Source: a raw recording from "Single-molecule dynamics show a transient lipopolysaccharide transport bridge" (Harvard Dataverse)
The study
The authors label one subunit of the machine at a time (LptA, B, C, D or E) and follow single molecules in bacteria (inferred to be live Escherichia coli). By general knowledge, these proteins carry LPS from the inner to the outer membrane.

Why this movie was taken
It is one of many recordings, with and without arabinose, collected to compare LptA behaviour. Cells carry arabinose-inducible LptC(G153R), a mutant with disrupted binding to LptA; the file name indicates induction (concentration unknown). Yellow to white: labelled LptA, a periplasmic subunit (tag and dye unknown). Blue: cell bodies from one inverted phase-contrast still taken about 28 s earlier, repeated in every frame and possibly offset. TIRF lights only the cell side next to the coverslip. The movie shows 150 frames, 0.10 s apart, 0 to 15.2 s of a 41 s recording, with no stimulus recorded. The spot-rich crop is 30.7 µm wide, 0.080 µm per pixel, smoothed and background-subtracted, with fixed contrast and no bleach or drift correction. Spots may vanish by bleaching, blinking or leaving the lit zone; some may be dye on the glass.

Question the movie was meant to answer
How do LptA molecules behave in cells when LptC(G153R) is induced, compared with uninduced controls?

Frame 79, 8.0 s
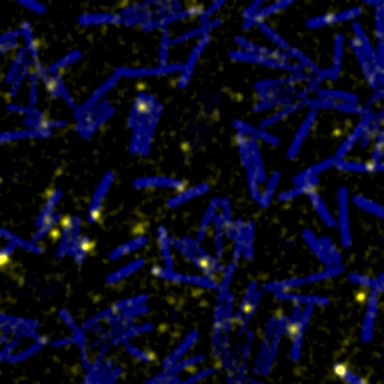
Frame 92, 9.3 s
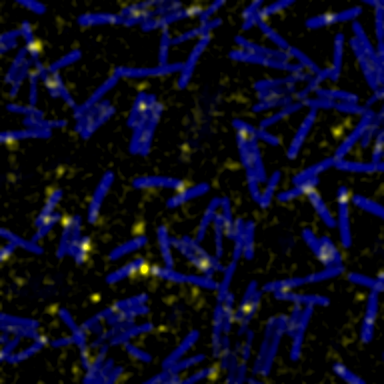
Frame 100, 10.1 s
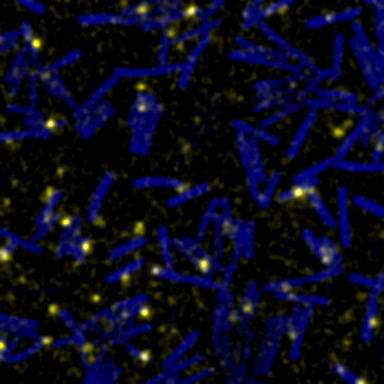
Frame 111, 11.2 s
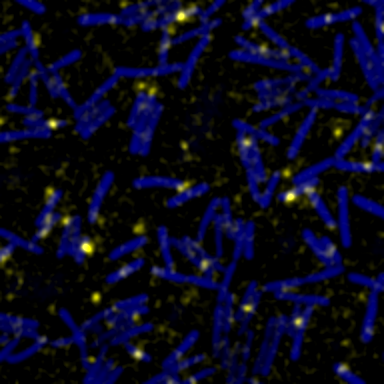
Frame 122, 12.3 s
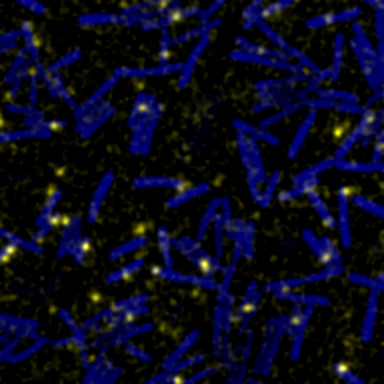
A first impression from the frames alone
LptA may travel toward one end of a short rod and back over about 4 s. Seen in frames: the notes describe separate sightings, but in order they look like one path. Signal lies toward the far half at 9.1–9.5 s, nearer mid-cell at 10.1–11.2 s and close to the original end at 11.6 s. It then returns through 12.1, 12.3 and 12.5 s and passes mid-cell before it is lost at 13.0 s. By eye from the contact sheets, the path is roughly 1.5 µm each way. Established: a free periplasmic protein would blur at 0.1 s per exposure. Inference: LptA may be riding a diffusing inner-membrane partner and exploring much of the cell, as expected if it is held at one end of the machine but not bridged. Gaps such as 9.9 s leave room for several emitters.

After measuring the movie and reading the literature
One LptA spot wanders along a rod and back
In one bacterium a single glowing LptA spot can be followed for about four seconds as it drifts about 1.5 micrometres along the cell and then returns, at a pace like that of proteins wandering in the inner membrane, although what carries it was not tested.

The tests that would name the carrier, two-colour tracking with LptC or LptD, cannot be run here, and the source paper could not be opened. What follows concerns one track in one rod.

LptA is the soluble link between the inner-membrane LPS exporter and the outer-membrane LptD/E pore. Tied at both ends it should hardly move; held only at the inner membrane it should drift with its partner; free, it should be too fast to form a sharp spot in 0.1 s.

The path is real. A static spot lasted until frame 68, then the rod was nearly empty apart from two brief appearances. From frame 90 to 128 a compact spot was localised in 37 of 39 frames; 32 exceed a level that gave no false peaks in quiet strips. It moved from about 2.0 to 0.55 µm and back to 2.3 µm along a 3.15 µm axis. Shuffling the frames nearly quadruples the mean step, and reference spots stay fixed within about 0.04 µm. Smoothing, background subtraction and cropping could not create a moving spot while neighbours stand still.

One correction: a brighter static spot near the far end in frames 91-94 coexisted with the mover. The reader's 'two spots at once' test was thus met for four frames. Intensity also varies and two frames are missing, so a handover is unlikely, not excluded.

The motion needs no motor. Short-lag steps match a random walk of about 0.2 µm²/s. Against that, the last leg looks persistent: only 2-4% of simulated walks are as curved, and 5 of 53 pooled mobile tracks reach its value where about two are expected. Slower walks exceed it in 12%, so mixed mobilities could fill that tail, and this track was chosen for its look.

The carrier is inference. The speed falls among inner-membrane values of 0.13 to 0.4 µm²/s, while the outer-membrane proteins consulted are confined. But some inner-membrane proteins are confined or slower, and induced LptC(G153R) binds LptA poorly, so the partner is open.

Mobile LptA occurs in 5 of 5 other movies; smaller out-and-back paths in 3 of 5, one uninduced. Mobile tracks made up 12-25% of long tracks in four induced movies and 3% in two uninduced ones, suggestive only because crops differ.

By title and record LptA mobility is the study's subject. This is a confirmed, ordinary example of what the experiment was built to measure.

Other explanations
1. Several molecules in succession (about 7%). For: gaps at 98 and 104 with faint frames beside them, a second emitter in 91-94, variable intensity, and two stray appearances in the 43 frames examined outside the track (frames 69-89 and 129-150). Against: shuffle test, small steps across gaps, near-empty rod before and after. A handover at a gap cannot be excluded.
2. Directed or persistent movement (about 5%). For: frames 116-128 cover 1.65 µm in 1.2 s, up to 10 same-sign steps; simulated walks reach this MSD ratio in about 2% (1D) and 2-4% (2D, same selection, D 0.1-0.2); 5 of 53 pooled tracks reach its 2D ratio of 6.3 where the null predicts about 2. Against: the track was picked for its look; slower walks (D 0.05) exceed the ratio in 12%, so mixed mobilities fill the tail; the pooled median of 3.4 matches the 2D null at D 0.1-0.15 (3.59-3.24).
3. LptA carried by LptD in the outer membrane (about 5%): published outer-membrane proteins are confined; LptD itself not tested.
4. Dye only or a cleaved tag in the membrane (about 5%): untested.
5. Free periplasmic LptA (under 3%): expected faster and blurred; sigma is only about 0.015 µm above static spots.
6. Stage drift, repeated frames (under 1%): excluded.

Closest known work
Nearest opened paper: PMC4276291, TIRF tracking in the E. coli inner membrane, model helix foci 0.2 ± 0.1 µm²/s (30-70 molecules each), TatA 0.13 µm²/s. Same diffusion range; different proteins, no Lpt. What is left as new is only one LptA example, very likely covered by the unopened source paper.
- PMC10842706 (source; attempted, not readable): same experiment; values not compared.
- PMC5147803 (passages): TonB and FepA tracked, confined to radii 0.27 and 0.18 µm. This LptA path is longer. TonB shows that inner-membrane proteins can also be confined.
- PMC3637615 (passages): OmpA lacks long-range diffusion.
- PMC12594526 (passages): membrane-bound RNase E 0.018 µm²/s, much slower.
- PMC8727689 (passages): LptA is degraded without its docking sites; no tracking.
- PMC13742822, PMC12738788 (opened): Lpt structures, nothing relevant found.

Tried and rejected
- Noise: quiet-strip control, no false peaks at level 80 in 1,500 strip-frames. The noise window in a check contained the static spot and is discarded.
- Chance linking: rejected by the shuffle.
- Drift: rejected.
- Directed motion: not adopted after 1D and 2D nulls.
- Full pole-to-pole travel: rejected, the far-end spot in 91-94 is a second static emitter.
- Turning at the old static site (0.55-0.66 against 0.635 µm): one coincidence, not used.
- Induction effect: mobile share of long tracks 28/169, 6/41, 17/69, 16/136 (induced) and 3/100, 2/70 (uninduced). Suggestive only: crops were picked for spots and contrast differs.
- Processing: the movie is cropped, smoothed, enlarged 2x, background-subtracted and clipped. One static background and fixed contrast cannot move a spot, and static spots stay put, but smoothing limits width and intensity tests, and bright peaks saturate. No frame averaging; 150 consecutive frames.
- Blue still offset about 2-4 px from fluorescence, so across-rod positions were not interpreted.

